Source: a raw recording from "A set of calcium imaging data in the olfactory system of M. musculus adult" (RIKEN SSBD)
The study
Two-photon GCaMP imaging in living adult mice, at several stages of the olfactory system, compares activity during nasal airflow (natural breathing, artificial sniffing or continuous flow) and during odors at several dilutions.

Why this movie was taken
It is one of a series pairing benzaldehyde or valeraldehyde (1:100) with periodic or continuous airflow. This trial is labelled benzaldehyde, continuous airflow (read from the file labels); the odor itself may be pulsed. The tissue is olfactory bulb, mitral/tufted cells, inferred to be dendrites in glomeruli; the GCaMP variant is not recorded. Both panels show the same 509 x 24 µm strip, 0.66 µm per pixel. Top: gray fluorescence, lightly smoothed. Bottom: dF/F against the mean of 47-52 s, 4 µm blur: black no change, red +30%, yellow +80%, white +150% or more, blue -25%, cyan -50%. There are 207 frames, 0.106 s apart, each averaging 3 scans, covering 47.0 to 68.8 s of a 76 s recording. Stimulus times are not recorded; odor onset at about 54 s is inferred from other signals in the series. There is no motion or bleaching correction, and detector offset is not subtracted, so movement or drift can also change the colors. The strip may be uneventful.

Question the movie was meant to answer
Does fluorescence along the strip change around the presumed odor time under continuous airflow, and if so where, when and in which direction?

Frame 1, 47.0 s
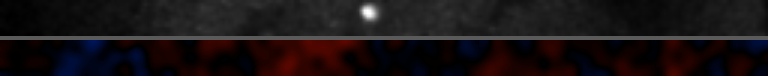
Mitral and tufted cells, the output neurons of the olfactory bulb, are being watched in a living mouse, probably through their apical dendritic tufts in the glomerular layer. From other work, sensory neurons expressing the same odorant receptor converge on a glomerulus and release glutamate there. This depolarizes the tufts, calcium enters and GCaMP brightens, while periglomerular and granule cell inhibition limits or suppresses the response. Olfactory sensory neurons also respond to air pressure, so breathing normally gives the bulb a rhythm. Continuous airflow should weaken that rhythm, letting the experiment ask how benzaldehyde is represented without it.

The strip is now in its reference period, about 7 s before the inferred odor onset. Most of the neuropil is dim and diffuse, with no clear glomerular borders. One compact, very bright body about 10 µm across stands out, yet it sits near its own baseline, so its brightness need not mean activity. It could be a soma or dendrite rich in indicator, or an unhealthy cell. Beside it, a glomerulus-sized stretch of neuropil is modestly above baseline, and tissue farther along on that side is slightly below. This probably reflects ongoing fluctuation plus noise or slight movement; a single frame cannot separate them.

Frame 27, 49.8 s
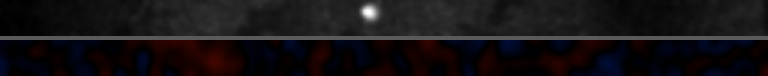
The mitral and tufted tufts remain at rest, with no sustained rise or fall anywhere along the strip, as expected for the reference period before the inferred odor. The raised neuropil beside the bright body had lost its elevation within about half a second, returned weakly near 48.4 s and was gone again, so it was a passing fluctuation.

Some of these small swings span whole patches. The slightly brighter, glomerulus-sized neuropil farther from that body dips by about 4% around 49.3 s and is modestly above baseline by 49.8 s. Independent pixel noise would not readily cover 50 µm or more together, so tufts sharing one glomerulus may be receiving common spontaneous or airflow-driven input; slight focus shifts could do the same. The bright body stays in place, which argues against large sideways movement. No breath-like rhythm appears in any region. In a companion trial with periodic airflow, this same glomerulus swings by roughly 25% above and below its mean with every 0.6 s artificial sniff, so steady flow seems to have removed that mechanical drive.

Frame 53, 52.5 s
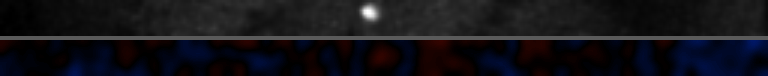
The mitral and tufted dendrites are still at rest, with no lasting rise or fall anywhere along the strip at 52.5 s, about 1.5 s before the inferred odor onset. The patch of neuropil that was above baseline at 49.8 s had lost its elevation by 50.2 s. The neuropil beside the bright body also went from slightly above to slightly below baseline in that step, was low again at 51.1 s, then returned to near or just above it.

These swings amount to only about 1-3% averaged over a region, and neighbouring regions do not rise and fall together. Common, strip-wide drive from airflow or breathing is therefore unlikely; local spontaneous input, noise and small focus shifts remain possible. The dim tissue at the far end from that earlier patch is low at 51.6 and 52.5 s but not at 52.1 s, so it is not sustained inhibition. The bright body's slight rise at 52.5 s is equally small. An odor response would have to outlast or exceed these swings.

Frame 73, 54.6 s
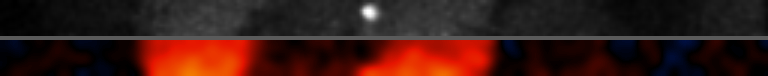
Two groups of mitral/tufted dendrites have abruptly become active, almost certainly the tufts of two glomeruli responding to benzaldehyde. At 54.3 s both were still within the resting flicker; by 54.6 s both stood about 30-60% above baseline. One patch is roughly 75 µm wide and the other, beside the bright body, about 90 µm. These are typical mouse glomerular widths, and the sharp edges now reveal borders that were hard to see at rest.

Probably, receptor neurons sensitive to benzaldehyde release glutamate in both glomeruli, depolarizing the tufts and admitting calcium. The rise fits odor onset near 54 s plus delivery and transduction delay, although an airflow change at the same moment could contribute.

The neuropil between them rises only faintly, and the rest of the strip shows no clear activation or suppression. The bright body neither shifts nor clearly brightens, so movement is an unlikely cause, and it does not appear to share its neighbour's response.

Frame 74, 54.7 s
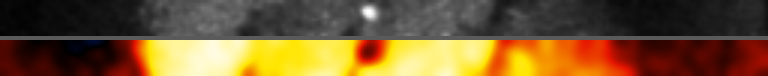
The odor response has spread within about a tenth of a second from two glomeruli to a continuous stretch of mitral/tufted dendrites roughly 320 µm long. The first two tufts climb to about 100-150% above baseline. The neuropil between them, barely raised at 54.6 s, is now near 80-110%, and a new patch about 90 µm wide beyond the second glomerulus reaches about 50-80%. A weaker line between that patch and its neighbour suggests a glomerular border, so probably at least four glomeruli are responding.

The newcomers are too strong, relative to their earlier silence, to be mere optical spill from their neighbours. Their receptor neurons probably bind benzaldehyde less tightly and cross threshold later; excitation through external tufted cells could also contribute. An airflow change could also recruit many glomeruli together.

Both ends of the strip remain weak, so activation is not uniform. The bright body stays in place and changes little fractionally, though its high baseline could hide a modest rise.

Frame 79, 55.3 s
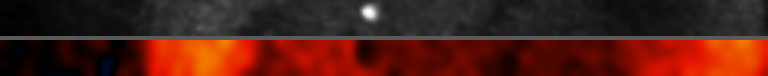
The mitral/tufted response turns out to be a brief volley with glomerulus-specific timing. The first two tufts were already near their peak at 54.7 s. The neuropil between them and the patch beyond the second peak around 54.8-54.9 s. The far end beyond that patch, nearly silent at 54.7 s, reaches about 120-150% by 55.0 s while the others are already fading. The opposite end manages only a brief 30-45%. Such staggering probably reflects differing receptor sensitivity, though local circuitry may add delay.

By 55.3 s the first glomerulus and the late end keep roughly 40-50%, whereas the second has fallen to about 10-20% despite a similar early start, so its input probably stopped sooner or was inhibited harder. The second glomerulus can lose about half its signal within a tenth of a second, so calcium is cleared and the indicator recovers quickly here. Presynaptic and periglomerular inhibition, receptor adaptation or a short odor pulse could end the volley. A breath is less likely, because no breath-like rhythm was present before the odor.

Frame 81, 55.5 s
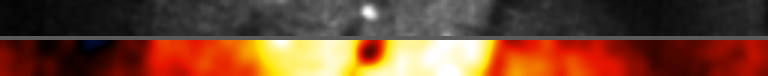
A second volley begins at 55.4 s, about 0.7 s after the first, so the second glomerulus was only briefly quiet. Its mitral/tufted tufts jump from about 10-20% to 70-90% above baseline, then to 120-150% or more by 55.5 s. The neuropil toward the first glomerulus now rises with them. The patch beyond them dips to baseline, then reaches about 30-50%.

The first glomerulus, an early leader before, stays near 30-40%, while the far end keeps fading. Recruitment order is therefore not fixed, which weakens my explanation that the in-between neuropil responded later because its receptors bind less tightly. Adaptation or lingering inhibition might hold the first glomerulus back.

Renewed receptor input drives this volley, most simply a second pulse of odor. Residual breathing would need to appear only with the odor, since no such rhythm was visible at rest; two events cannot yet establish a period. The bright body stays put and rises little amid strongly active neuropil, arguing against sideways movement, though not focus shifts.

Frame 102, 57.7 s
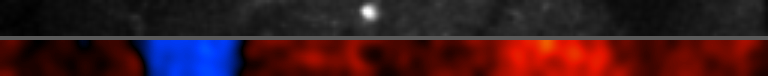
The first glomerulus, which helped lead the initial volley, has been pushed below rest while its neighbours fire in metronomic volleys. Three more sweep the strip, peaking in the second glomerulus near 56.1, 56.7 and 57.3 s. The second glomerulus and the patch beyond reach about 120-150% each time and the opposite end about 40-60%, sinking between. The first glomerulus fell from about 35% above baseline at 55.5 s to about 10% below at 55.9 s. It edged just above rest at 56.1 s, managed only partial recoveries in the next two volleys, and sank to roughly 20-25% below between them and at 57.7 s.

The even 0.6 s spacing equals the artificial sniff period used in this series, so the odor is probably delivered in clocked pulses; free breathing would be less regular.

Falling below rest implies loss of ongoing activity. Interglomerular inhibition could do this: a preprint links it to mitral/tufted glomeruli with high-affinity input whose output falls as odor gets stronger [PMC11908152]. Alternatively, receptor neurons held depolarized may fall silent, shown directly where olfactory marker protein is missing [PMC7198493]. Partial recoveries could be residual input or stray light. The sharp borders and stationary bright body make tissue movement unlikely.

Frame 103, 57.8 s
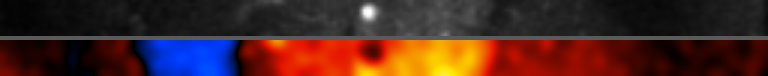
The second glomerulus begins another volley on schedule while the first stays suppressed. Beside the bright body, the mitral/tufted tufts jump from about 10% above baseline to 60-70% within one frame, and the neuropil toward the first glomerulus reaches about 30-40%. This surge starts about 0.6 s after the previous one, which peaked in this glomerulus near 57.3 s, so the beat is unchanged. Such constancy suits clocked odor pulses better than breathing.

The first glomerulus holds at about 20-25% below baseline through this rise. Light scattered from the second glomerulus alone therefore does not lift it, though the adjoining opposite end is not yet active. Either sustained inhibition or silenced receptor input would fit.

The patch beyond the second glomerulus falls from about 30% to 20% as its neighbour rises. It peaked about one frame later in the previous volley and is still fading from it, so the two glomeruli are offset in time rather than opposed. They probably receive or cross threshold for each odor pulse at different moments. The sharp border between them argues against a shared focus shift.

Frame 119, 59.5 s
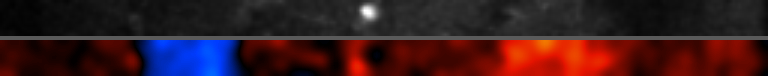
The mitral/tufted network keeps firing strip-wide volleys every 0.6 s, and only the first glomerulus stays suppressed. Volleys peak in the second glomerulus near 57.9, 58.5 and 59.1 s, alternating with near-rest troughs. Each carries the second glomerulus and the patch beyond it above 120%, and both ends join in. The interval varies by only a few hundredths of a second, and the same beat recurs in the repeat trial and with valeraldehyde. It must therefore come from the apparatus, almost certainly odor pulses riding on the continuous flow, rather than from residual breathing.

In each cycle the patch beyond fires just after the second glomerulus, so their apparently opposite changes are one volley arriving later.

The first glomerulus sits about 20-25% below rest in troughs and nearly regains baseline at 59.2 s. Its lifts coincide with the later-firing patch and opposite end rather than with the second glomerulus. Weak, late residual input or light from the opposite end could explain this. Paired rise and fall flanking the bright body suggest a roughly 1 µm shift, too small to create these glomerulus-wide signals.

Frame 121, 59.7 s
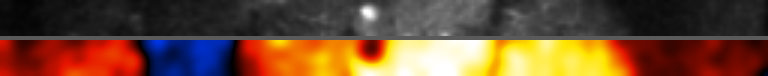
The second glomerulus leads another volley, 0.6 s after the one before, and its neighbours follow within a frame. At 59.6 s only its mitral/tufted tufts climb, to about 30-40% above baseline with a sharp edge, while the patch beyond is still fading to about 15% and the neuropil toward the first glomerulus is at rest. By 59.7 s the second reaches about 130-150%, the patch beyond 80-120% and the in-between neuropil 50-80%. The far end has barely moved.

This order supports staggered arrival over local inhibition for the apparent opposite changes. The second glomerulus's receptor neurons probably cross threshold earlier in each odor pulse, though faster local excitation could contribute.

The first glomerulus eases only from about 25% to 10-15% below rest, despite active tissue on both sides. Stray light could produce that small lift; weak residual input remains possible. Its persistent deficit suggests suppression outlasting individual cycles.

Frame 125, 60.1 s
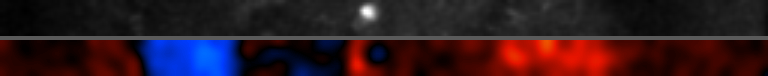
The volley finishes crossing the strip and then collapses, leaving most mitral/tufted tufts near rest. The patch beyond the second glomerulus peaks at 59.8 s, near 120-150% above baseline, as the second begins to fade. The far end joins in that same frame at roughly 40-65%, supporting staggered arrival. By 60.1 s the second glomerulus retains only about 10%, while the patch beyond holds about 25-30%. Such rapid loss suggests that input stops abruptly and that calcium is cleared between cycles; local inhibition may help.

The first glomerulus briefly rises to about baseline at 59.8 s, then sinks to roughly 25% below rest. The lift spans nearly its full width. Its deepest part, toward the in-between neuropil, stays about 10% below at the peak, but it is also the lowest in the troughs. The whole glomerulus therefore moves together, as expected if its tufts share one weak input; out-of-focus light remains possible. Either way, each pulse of drive lifts this glomerulus only briefly from its suppression.

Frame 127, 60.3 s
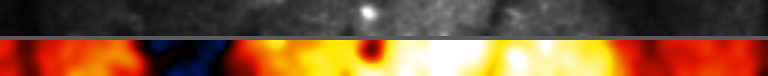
The second glomerulus again fires first, opening another strip-wide volley 0.6 s after the last. At 60.2 s its mitral/tufted tufts reach about 60-80% above baseline up to a sharp border, while the patch beyond barely changes and the in-between neuropil stays at rest. One frame later the second glomerulus reaches about 140% or more, the patch about 120-150% and the in-between neuropil 70-100%. Both ends join at roughly 25-50%. This repeated lead supports an earlier threshold crossing in its receptor neurons, though their input could simply arrive sooner.

The first glomerulus stays about 25% below rest while the second starts alone, then rises almost to baseline, evenly across its width, as tissue on both sides activates. That timing suits either shared weak input or out-of-focus light from adjoining tissue. Even this strong volley leaves it without a clear rise above rest, so its suppression persists.

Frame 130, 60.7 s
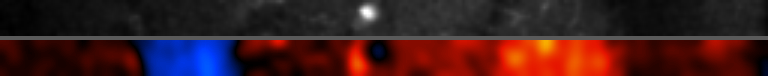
The volley collapses in the same staggered order in which it spread, and the first glomerulus falls back into suppression with it. The second glomerulus's mitral/tufted tufts lose roughly a third to two thirds of their signal per frame, from about 140% or more to about 15-20% by 60.7 s. The patch beyond holds near 120% at 60.4 s and still retains about 35-40% at the end, while the far end peaks only at 60.4 s. This again fits delayed input to those regions, although slower calcium clearance could prolong the patch's signal.

The first glomerulus reaches baseline at 60.4 s, then drops to about 10% below by 60.5 s and about 20% below by 60.7 s. Its lift shrinks roughly in step with activity on both sides, so shared input and out-of-focus light both remain plausible. The renewed deficit has sharp, glomerulus-sized edges while neighbours end slightly above rest, supporting local suppression or lost receptor drive over a strip-wide focus change.

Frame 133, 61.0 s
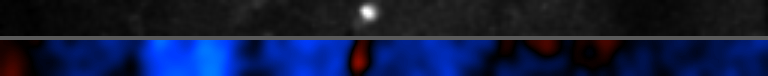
The odor-driven drive fails to return, and most of the strip's mitral/tufted tufts sink below rest, so suppression is no longer confined to the first glomerulus. The second glomerulus reaches baseline at 60.8 s and lies about 10-15% below by 61.0 s, while the in-between neuropil falls to roughly 15-20% below. The patch beyond, always late, loses about half its signal or more per frame and ends near baseline. The first glomerulus deepens to nearly 30% below.

At the steady 0.6 s spacing, the second glomerulus should have been climbing again by about 60.85 s, but it only falls. The train of odor pulses has probably ended.

Falling below rest probably reflects lingering inhibition or reduced ongoing input, unmasked between volleys. A repeat trial shows the same drop at the same stage, which makes a chance focus shift a poor explanation. The first glomerulus's sharp-edged extra depth points to local suppression or lost receptor drive on top of the shared fall.

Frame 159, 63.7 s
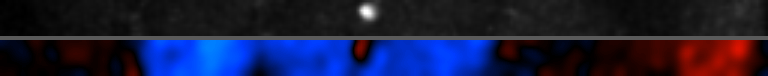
The repeated volleys have stopped, probably because the odor pulses have ended, and a lasting suppression has settled over three neighbouring mitral/tufted regions. The first glomerulus holds at about 25-35% below rest. The in-between neuropil and second glomerulus deepen to about 20-25% below and stay there through 63.7 s. No 0.6 s rhythm survives in these three regions.

The patch beyond the second glomerulus sinks modestly, to about 10-15% below, then recovers to near rest, although it too fired strongly. Aftereffects therefore do not simply follow response size. Persistent inhibition or lost tonic receptor input could hold the other regions down.

The far end instead moves from about 10% below rest at 61.4 s to around rest by 61.9 s, wavers, then reaches about 15-20% above by 63.7 s. Delayed input or release from inhibition is possible. The sharp border at the second glomerulus and the same pattern in a repeat trial argue against a shared focus-related decline.

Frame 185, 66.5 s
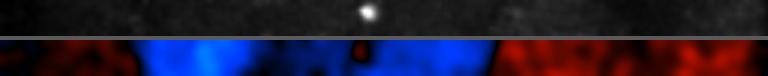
The mitral/tufted regions are leaving the odor's aftermath at different rates, so the suppression is not one shared state. The in-between neuropil recovers gradually from about 20% below rest at 64.1 s to only 5-10% below by 66.5 s. The first glomerulus stays about 25-30% below and the second about 20% below, some six seconds after the last clear volley. Local inhibition or lost tonic receptor input could explain these deficits, perhaps easing sooner in the in-between region.

The patch beyond the second glomerulus moves the other way. It is near rest until 64.7 s, then rises to about 10% by 65.1 s and reaches about 10-15%, without visible volleys. Rebound from inhibition or renewed weak input is plausible. The sharp border between opposite states argues against uniform drift, and a repeat trial ends with the same pattern, which random focus drift would not readily reproduce.

The far end falls nearly to rest at 64.1 s, then fluctuates irregularly around 10-25%, so the peak I noted at 63.7 s was partly fluctuation.

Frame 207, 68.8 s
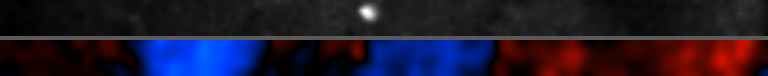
The mitral/tufted regions end the movie at separate stages of recovery. The in-between neuropil is back near rest from about 67.2 s, completing its gradual return. The second glomerulus eases from about 20% to 13-15% below rest, but the first stays about 25% below with only a hint of recovery, more than eight seconds after the last clear volley.

The first glomerulus helped lead the initial volley and was suppressed earliest, so its receptor neurons may be among the most sensitive and the slowest to regain the tonic activity they had before the odor. A companion trial with periodic airflow fits this: before benzaldehyde, this glomerulus follows each artificial sniff more strongly than any other part of the strip, loses that rhythm during the odor and regains it only over several seconds. Lingering odor or persistent local inhibition could also hold it down. Bleaching alone would not spare its neighbours, and a repeat trial ends the same way, so chance drift is unlikely.

The patch beyond the second glomerulus stays about 10% above rest. The far end wavers irregularly between about 10 and 35%, without a renewed volley.

Under continuous airflow, then, the presumed odor pulses evoked strong, staggered volleys followed by glomerulus-specific aftereffects in both directions.

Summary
Odorant receptor neurons drive the mitral and tufted tufts in each glomerulus, while local inhibition shapes the calcium signal. From 47 to 54.5 s the tufts showed only weak, local fluctuations and no breath-like rhythm. By 54.6 s two glomerulus-sized regions were active, and by 54.7 s activity covered about 320 µm, reaching 100-150% above baseline. The far end followed by about 55.0 s.

A second volley came about 0.7 s after the first, and the rest followed every 0.6 s, ten in all, the last at 60.3-60.4 s. After the first volley, the second glomerulus led the patch beyond it by roughly 0.03-0.14 s. The beat equals the series' artificial sniff period and recurs in a repeat trial and with valeraldehyde, so clocked odor pulses are much more likely than residual breathing. The first glomerulus, an early leader, fell below rest by 55.9 s and then regained baseline only briefly.

After 61 s no volley appeared. The first glomerulus stayed about 25-30% below rest to 68.8 s, the second recovered partly to about 13-15% below, the in-between neuropil returned to rest, and the patch beyond and far end finished slightly raised.

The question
Yes: fluorescence changes strongly just after the presumed odor time, first at 54.6 s and across most of the strip by 54.7 s. Its direction depends on place and time. Most regions show repeated increases until about 60.4 s, whereas the first glomerulus rises, then becomes suppressed, by about 20-25% in the troughs between volleys. At 68.8 s both glomeruli remain low while the patch beyond and far end are modestly raised.

The movie answers where, when and in which direction clearly for the large changes. The slow late ones are small, but a repeat of the same trial reproduces them, which makes chance drift unlikely. Valeraldehyde under the same continuous flow leaves no such deficit in the first glomerulus, so the pattern depends on the odor. Attribution to benzaldehyde is still partial: stimulus times are missing, and there is no odor-free trial here.

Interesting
1. The first glomerulus switches from early leader to lasting suppression while its neighbours keep firing. With periodic airflow this glomerulus carries the strongest sniff rhythm, and benzaldehyde abolishes it, so lost airflow-driven or tonic input is plausible. Sensitive receptor neurons may be silenced by sustained depolarization, or inhibition may take over. I am confident of the switch, but not its cause. Imaging receptor axons and tufts together across dilutions, with local inhibition blocked, would help separate these.

2. Volleys recur every 0.6 s despite continuous airflow, with the second glomerulus repeatedly leading. Odor pulses and different receptor thresholds could explain this without any sniff-like pressure change, although airflow pulses switched on only with the odor are not excluded. The rhythm and order are secure, while frame timing limits the delays. Recording nasal pressure and odor concentration with faster imaging, then changing dilution, would test both ideas.

3. Neighbouring regions end in opposite states across a sharp border. This could reflect glomerulus-specific inhibition, lost tonic input or rebound. I am confident of the second glomerulus's deficit, less sure of the small rises. Longer recovery, a calcium-insensitive reference dye and volumetric imaging would test for depth changes that follow the odor itself.

